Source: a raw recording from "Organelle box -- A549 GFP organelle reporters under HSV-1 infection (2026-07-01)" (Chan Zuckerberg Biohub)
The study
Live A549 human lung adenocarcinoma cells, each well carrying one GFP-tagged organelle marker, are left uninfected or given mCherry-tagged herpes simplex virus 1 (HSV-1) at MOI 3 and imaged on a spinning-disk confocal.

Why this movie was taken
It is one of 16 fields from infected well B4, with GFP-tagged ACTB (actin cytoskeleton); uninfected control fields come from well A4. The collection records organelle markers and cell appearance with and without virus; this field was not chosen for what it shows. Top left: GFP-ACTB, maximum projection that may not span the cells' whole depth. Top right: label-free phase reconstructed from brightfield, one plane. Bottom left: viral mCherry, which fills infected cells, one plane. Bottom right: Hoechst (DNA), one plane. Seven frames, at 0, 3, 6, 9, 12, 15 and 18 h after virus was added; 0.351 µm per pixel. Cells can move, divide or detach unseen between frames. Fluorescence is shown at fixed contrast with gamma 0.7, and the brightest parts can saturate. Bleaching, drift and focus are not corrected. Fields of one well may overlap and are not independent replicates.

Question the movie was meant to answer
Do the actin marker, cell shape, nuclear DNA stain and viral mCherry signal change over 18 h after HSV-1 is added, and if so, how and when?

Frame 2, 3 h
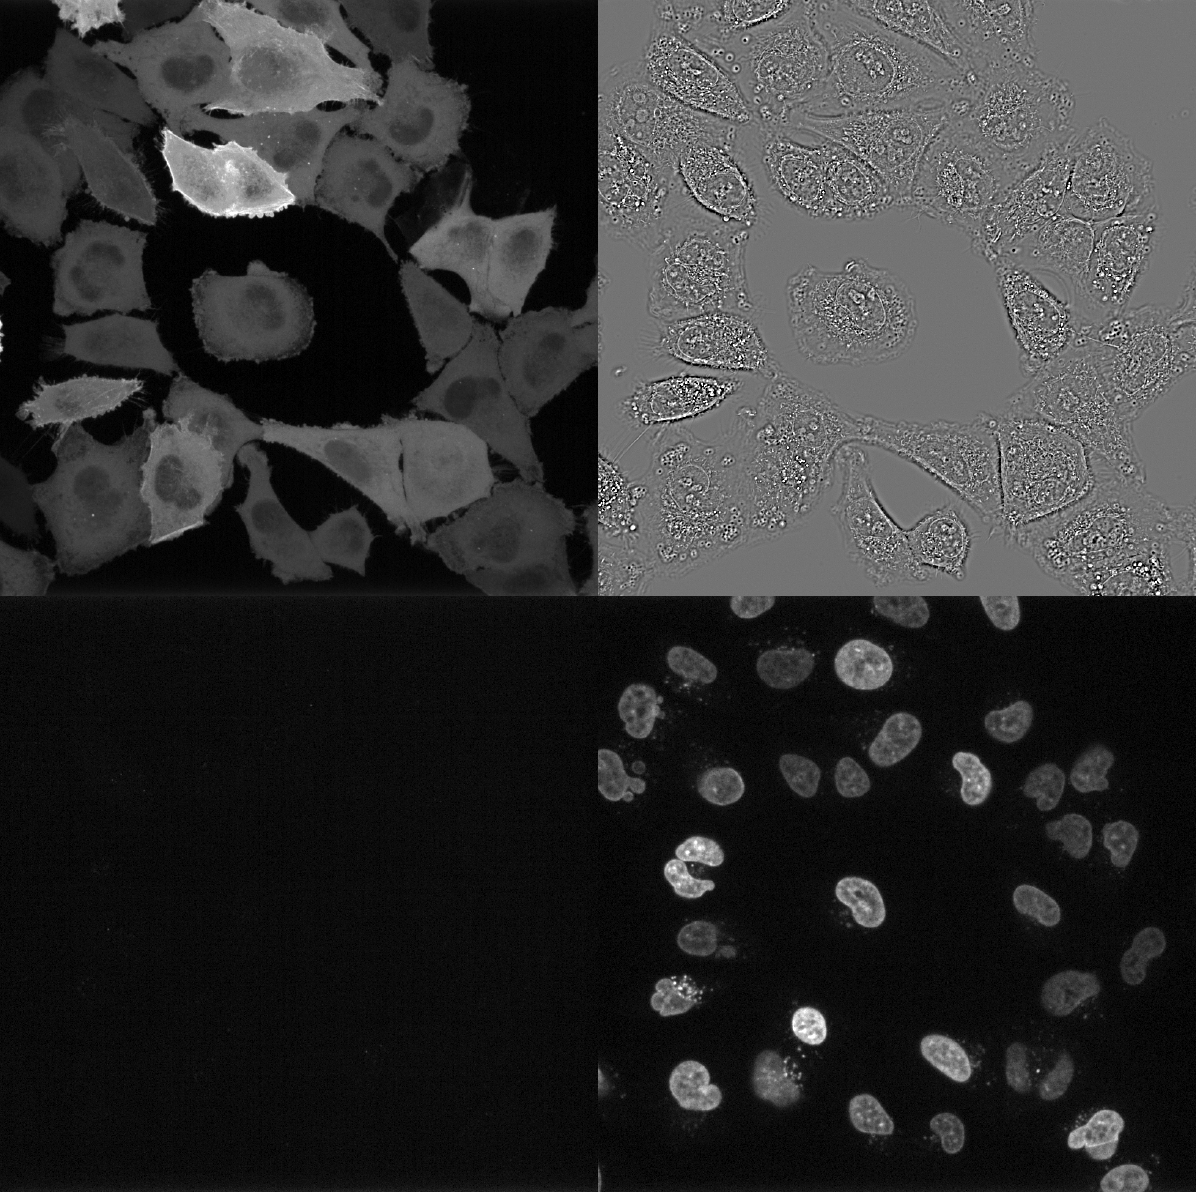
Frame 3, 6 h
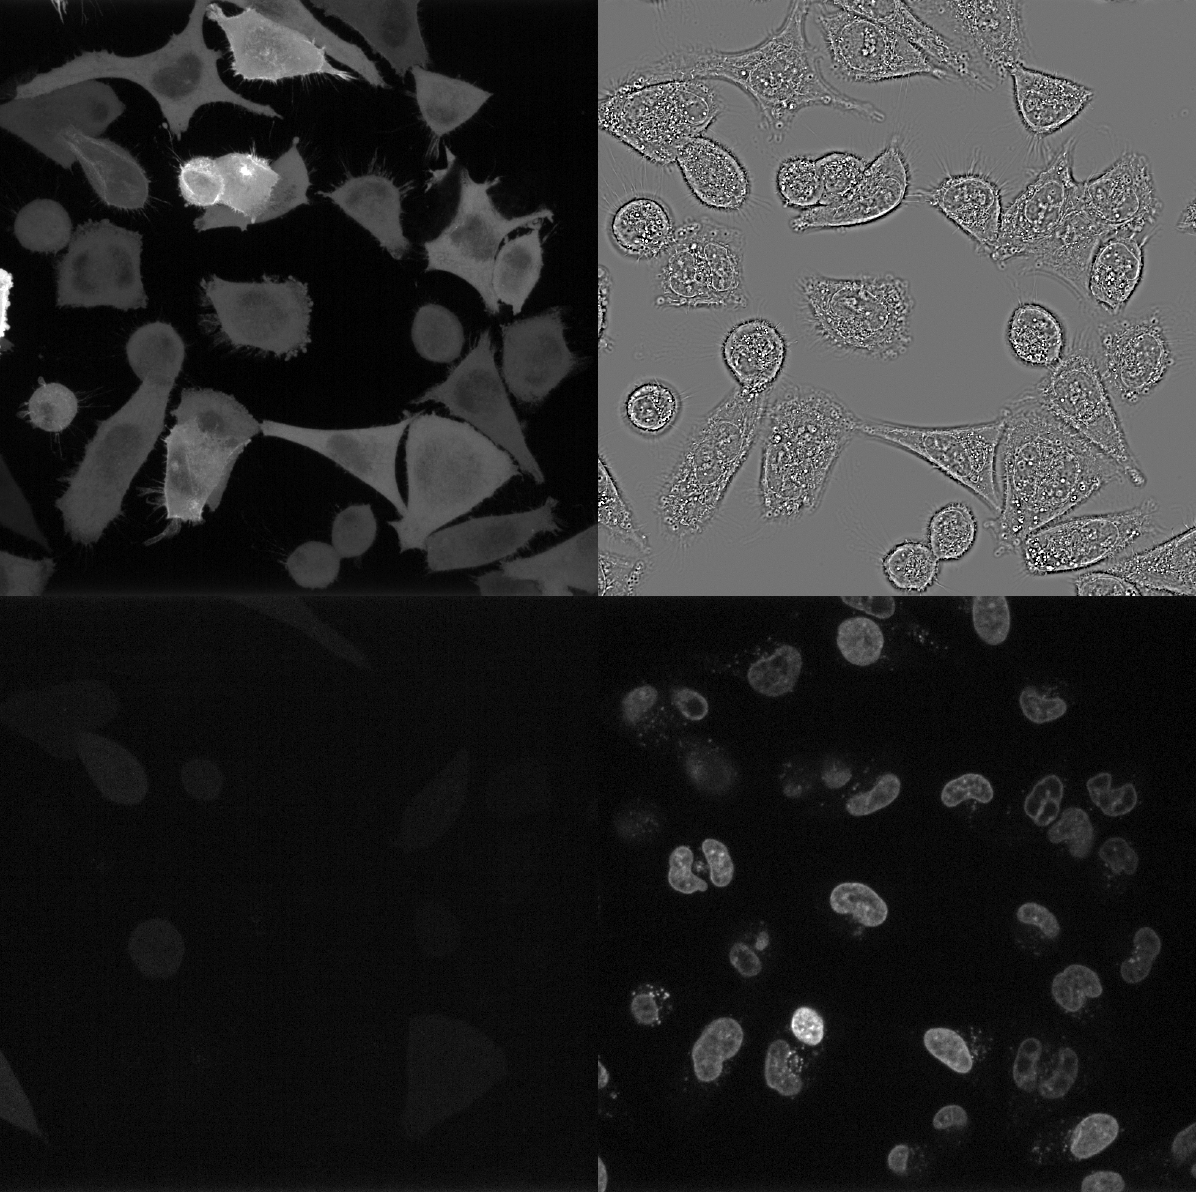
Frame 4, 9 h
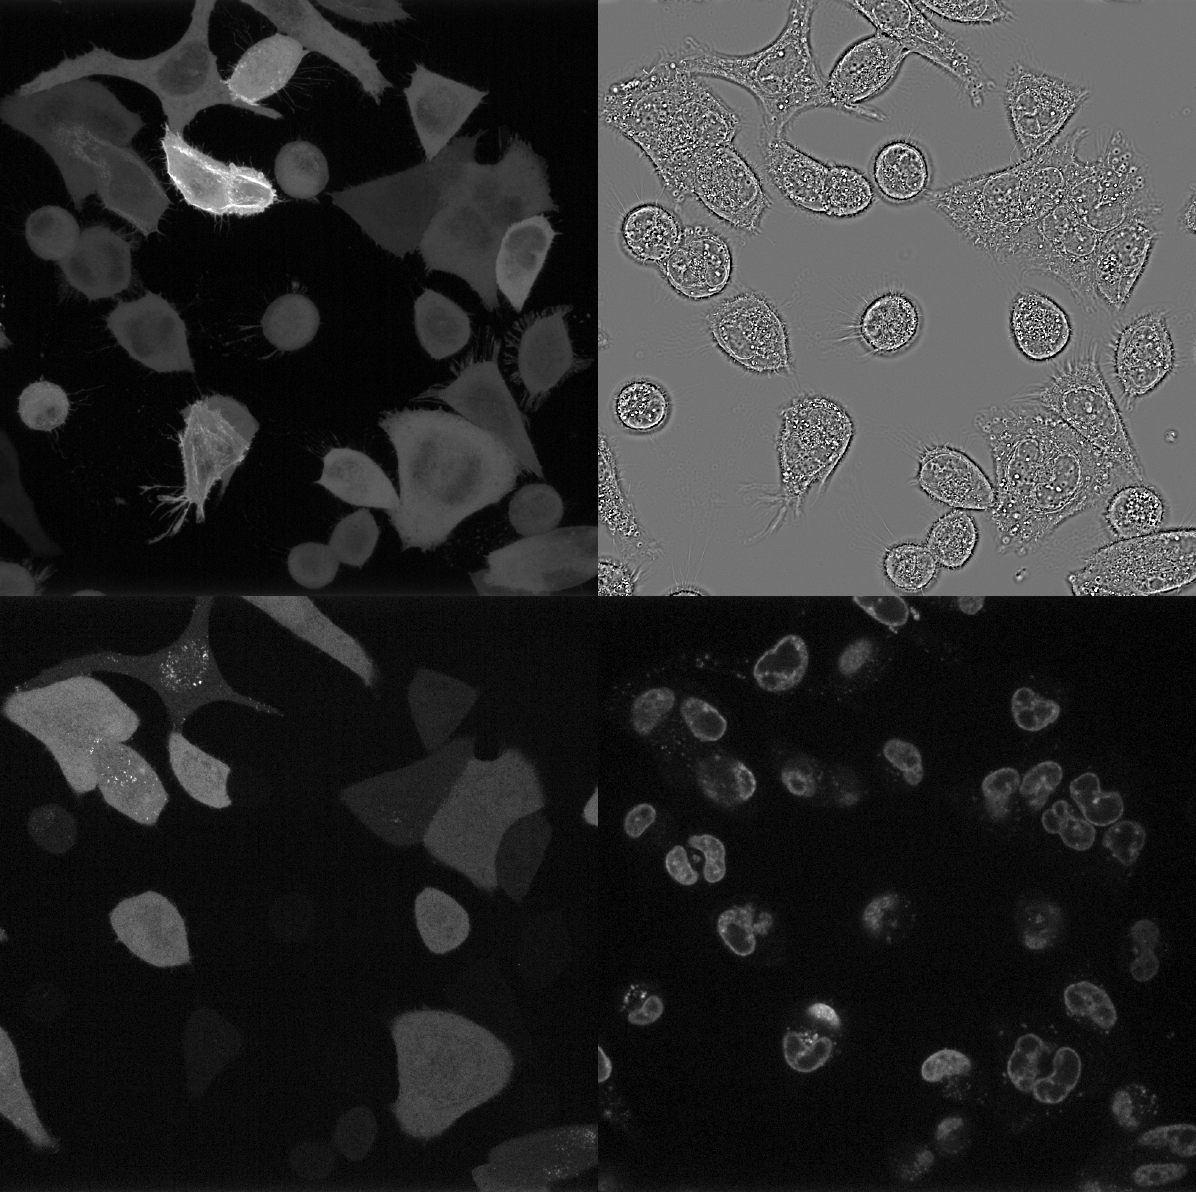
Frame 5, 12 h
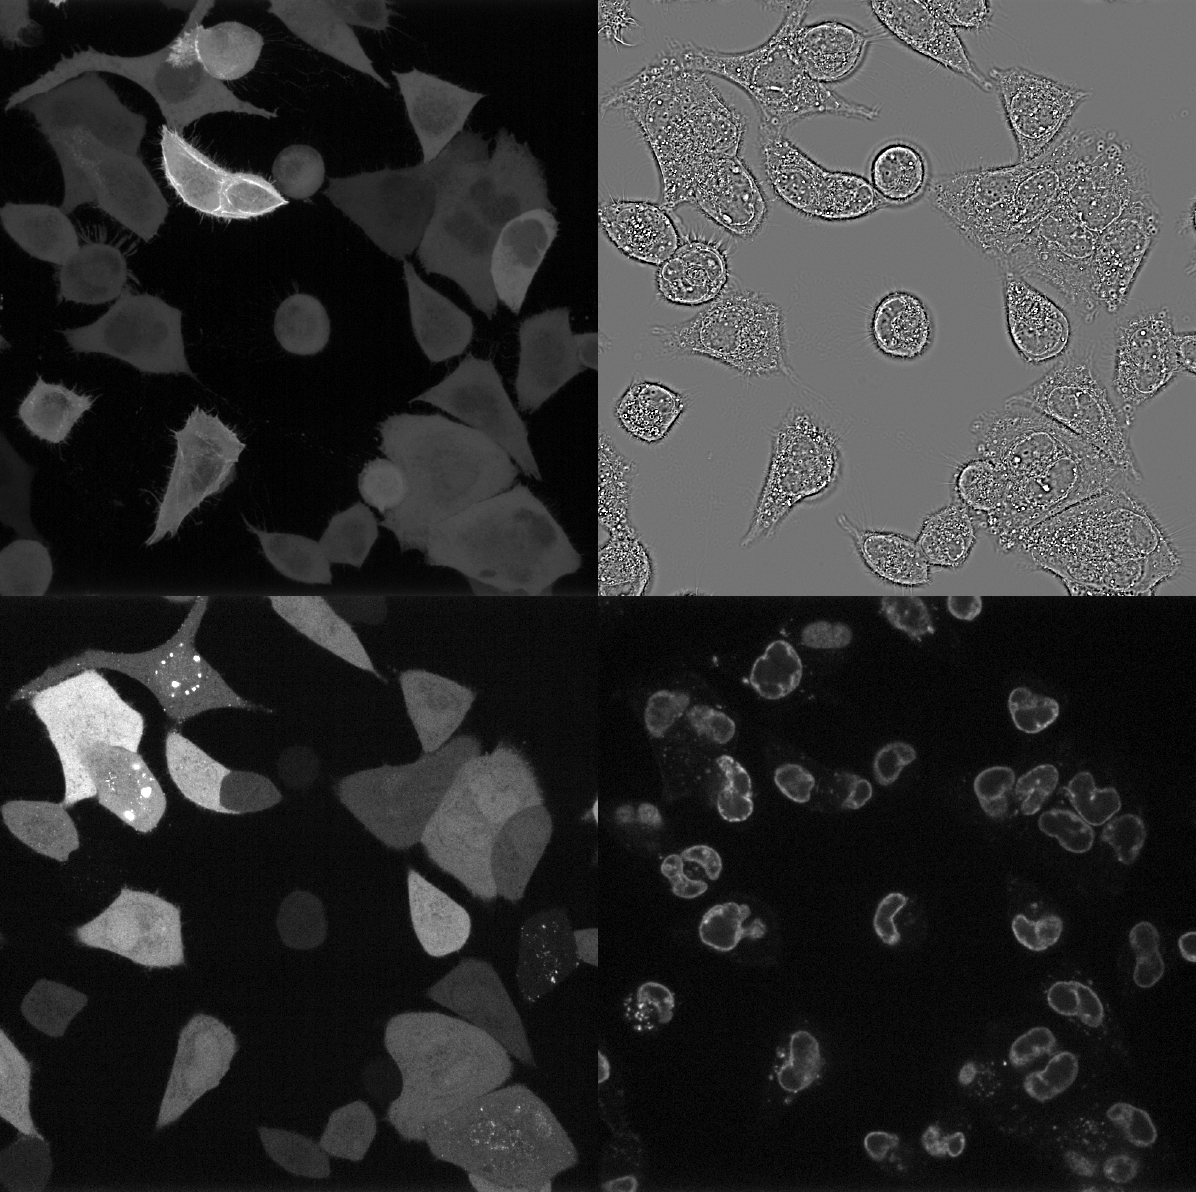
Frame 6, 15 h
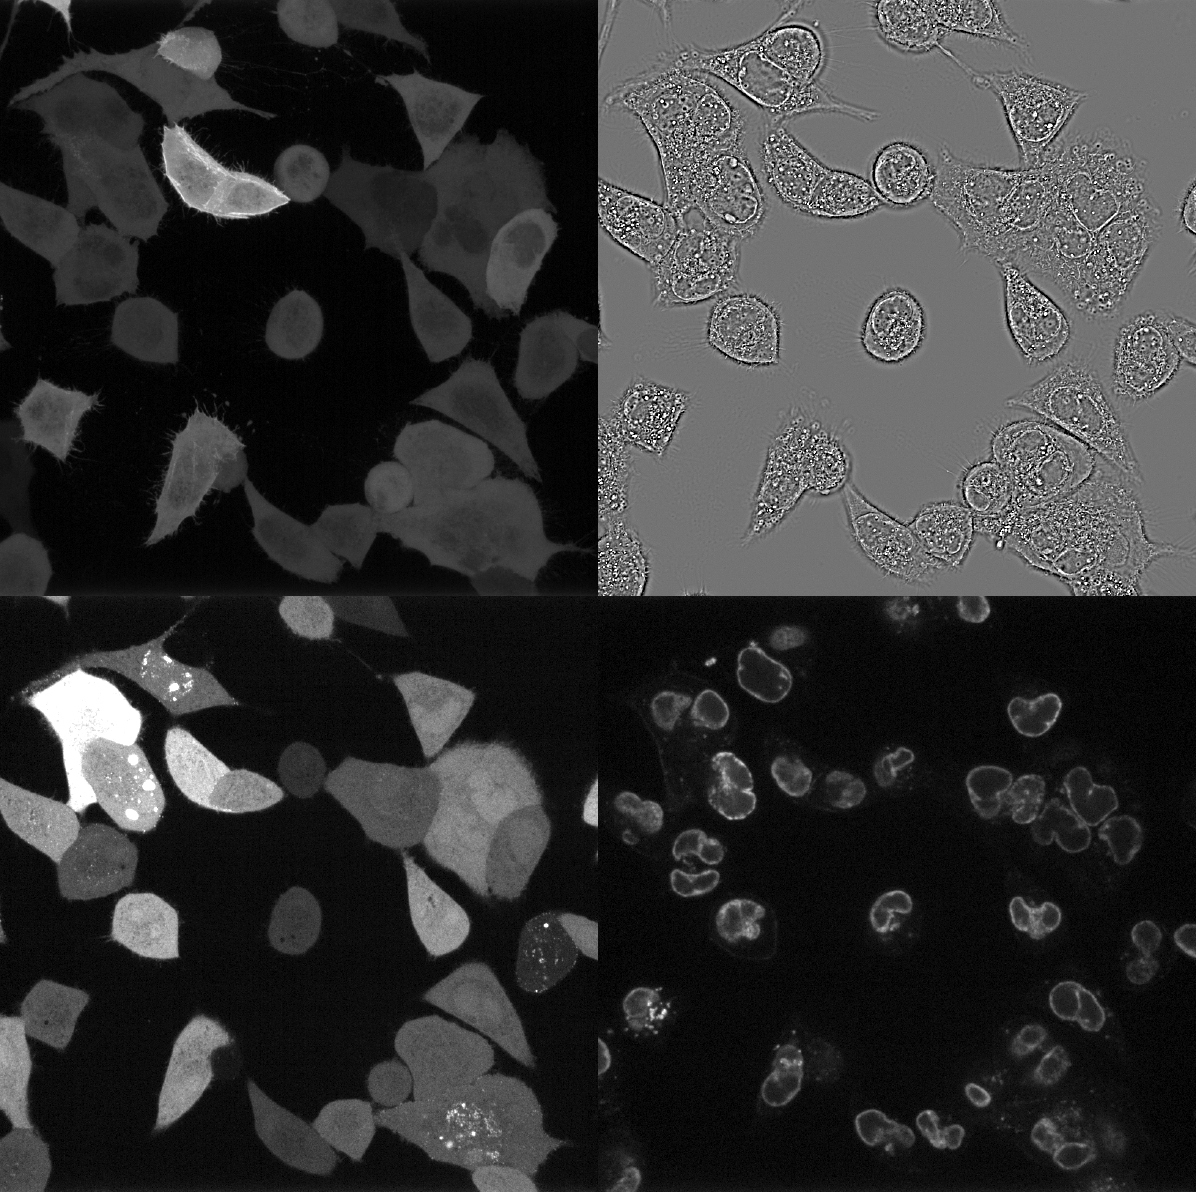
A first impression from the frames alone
Rounding precedes detectable viral reporter, and several cells re-spread as reporter rises. Seen: retraction starts by 3 h with mCherry at background and spreads at 6 h while mCherry is faint. From 9 to 15 h several rounded cells flatten and lose retraction fibres, often in the same interval as they gain mCherry. Known: HSV-1 cytopathic rounding is usually described as progressive and linked to viral gene expression. Inference: the early rounding may be a reversible response to entry or inoculum, separate from late cytopathic rounding, with re-adhesion partly permitted or driven once viral genes are expressed. The field as a whole does not recover, so this applies to individual cells only.

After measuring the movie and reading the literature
Herpes-infected cells round, then partly flatten again
In 31 of 36 hand-followed lung cells given herpes simplex virus, the cell was smallest just before or just as its viral fluorescent marker became visible, and 24 of 38 later regained at least 30% of their area, although what causes either step was not tested.

A549 cells given HSV-1 retract early. In the main field, GFP-covered area falls from 69% to 45% between 0 and 9 h while compact phase texture rises from 2% to 20%. Retraction has begun by 3 h, without detectable mCherry. Three other fields of the well agree. Two uninfected fields fill in instead, with mostly mitotic round cells; their cells were not tracked individually.

The tests that would establish cause (mock or inactivated inoculum, expression block, ROCK inhibition, faster imaging) cannot be run here. What can be counted is behaviour in 38 hand-tracked cells from four infected fields. Half-rounding preceded mCherry onset in 21 of 21 cells where both were measurable. Smallest size fell in the last negative or first positive frame in 31 of 36. Then 24 of 38 regained at least 30% of their area at maximum, 20 of 38 at their last frame. The lower-left ball grew from 305 to 607 µm² as mCherry rose from 1 to 83. A GFP-only outline gives 21 of 31, so halo and bleaching do not explain it, and phase agrees, so projection does not either. The single mCherry plane could shift onset in tall cells.

Re-spreading mostly follows onset: from 9 to 12 h, growth above 15% occurred in 14 of 19 positive cells but 5 of 15 crossing threshold. The reader's "same interval" is therefore loose.

A response to inoculum should be synchronous. Half-rounding instead tracks each cell's onset (rho 0.60, p 0.003), and the time of smallest size does so more strongly (0.81 to 0.85). I favour one infection-paced sequence. Reporter absence is not absence of viral expression, so early rounding need not be separate from the viral programme. That viral products aid re-adhesion is compatible, but only correlative.

Against this reading: three cells rounded near 5 h yet lit up very late or never; 14 of 38 did not regain 30%; three shrank to 18 h despite reporter; one re-spread and compacted again; growth faded after 15 h. Sampling is 3-hourly, selection was not blind, all fields share one well, and some large bodies look fused.

No paper accompanies the record. The nearest opened paper shows HSV-1 pUL7-pUL51 stabilising focal adhesions and delaying rounding (PMC5215335). Vaccinia is known for early rounding and late flattening (PMC6249643). What is left as new is re-spreading of the same HSV-1-infected cell after reporter onset. I found no report of it, in a limited search of open papers.

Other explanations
1. Synchronous entry, inoculum or medium-change response, separate from viral expression (the reader's inference): about 20% as main cause. For: retraction is under way at 3 h in all four infected fields; three cells round early with very late or no reporter. Against: half-rounding times vary and track each cell's onset. The record does not say how controls were mock-handled, so not excluded.
2. Clock time or space freed by neighbours, unrelated to infection stage: about 10%. For: almost all cells become positive anyway. Against: within-field permutation.
3. Fusion or merged segmentation: about 6% for the whole effect, but apparently real for some large multinucleate bodies. Against: isolated single cells re-spread with the phase rim vanishing. Some tracked outlines (main C, G) touch neighbours.
4. Artefact (halo, bleaching, focus, projection): about 4%. Against: GFP-only self-scaled outlines agree; cover falls at four thresholds; phase shows the same. Residual: mCherry is one plane, so a tall ball may be sampled differently, which could shift apparent onset.
5. Mitosis: explains control balls and perhaps one B_4_10 ball that became two. Against for the rest: no condensed chromosomes noticed by eye in tracked balls; Hoechst is also one plane, so not counted formally.

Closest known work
Nearest opened: PMC5215335 (relevant passages). HSV-1 pUL7-pUL51 localises to focal adhesions; cells infected with virus lacking it round and detach faster than wild type. Same: an HSV-1 product preserving adhesion. Differs: the passages read describe rounding, not re-spreading or alignment to a per-cell reporter. Left as new: partial re-spreading of the same cell after reporter onset.

PMC6249643 (opened, relevant passages): label-free time-lapse. Vaccinia-infected cells shrink and recover; it cites rounding early and flattening late. HSV-1-GFP (MOI 10, HeLa) shows CPE from 8-10 h, and the abstract says vaccinia but not HSV gave volume oscillation. Same: contract-then-recover with a virus. Differs: virus; volume not footprint; HSV sampled at 0 h then from 8 h. Its HSV result neither supports nor excludes ours.

PMC10374626 (opened, relevant passages): single-cell HSV-1 progression in HeLa and A549; a subpopulation with higher viral expression is smaller and rounder, which runs against a simple link between more expression and more spreading. Differs: fixed cells.

Not opened, openings only: PMC5686157, mouse CMV M25 and rounding; PMC10317221, vhs-VP22 and HSV-1 cytopathic effect, which might describe related shape changes.

From memory, untested: transient early rounding in human CMV; a check did not find it.

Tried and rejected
- Fully automatic segmentation: splits multinucleate cells and merges neighbours, so tracks were hand-picked and three tracks had visibly merged frames dropped. Selection was not blind.
- Connected-component GFP areas: fail for touching cells.
- Field-level rebound as evidence: weak, 0.45 to 0.47 in main, 0.48 to 0.54 at most (B_4_10), and cells can enter the field.
- Halo and bleaching artefact: tested, rejected. The GFP-only check covers 31 of the 38 cells; seven multi-segment or merged tracks were left out.
- Not done: Hoechst margination as a second infection clock, the other 12 infected fields, per-cell tracks in controls, a blinded cell choice.

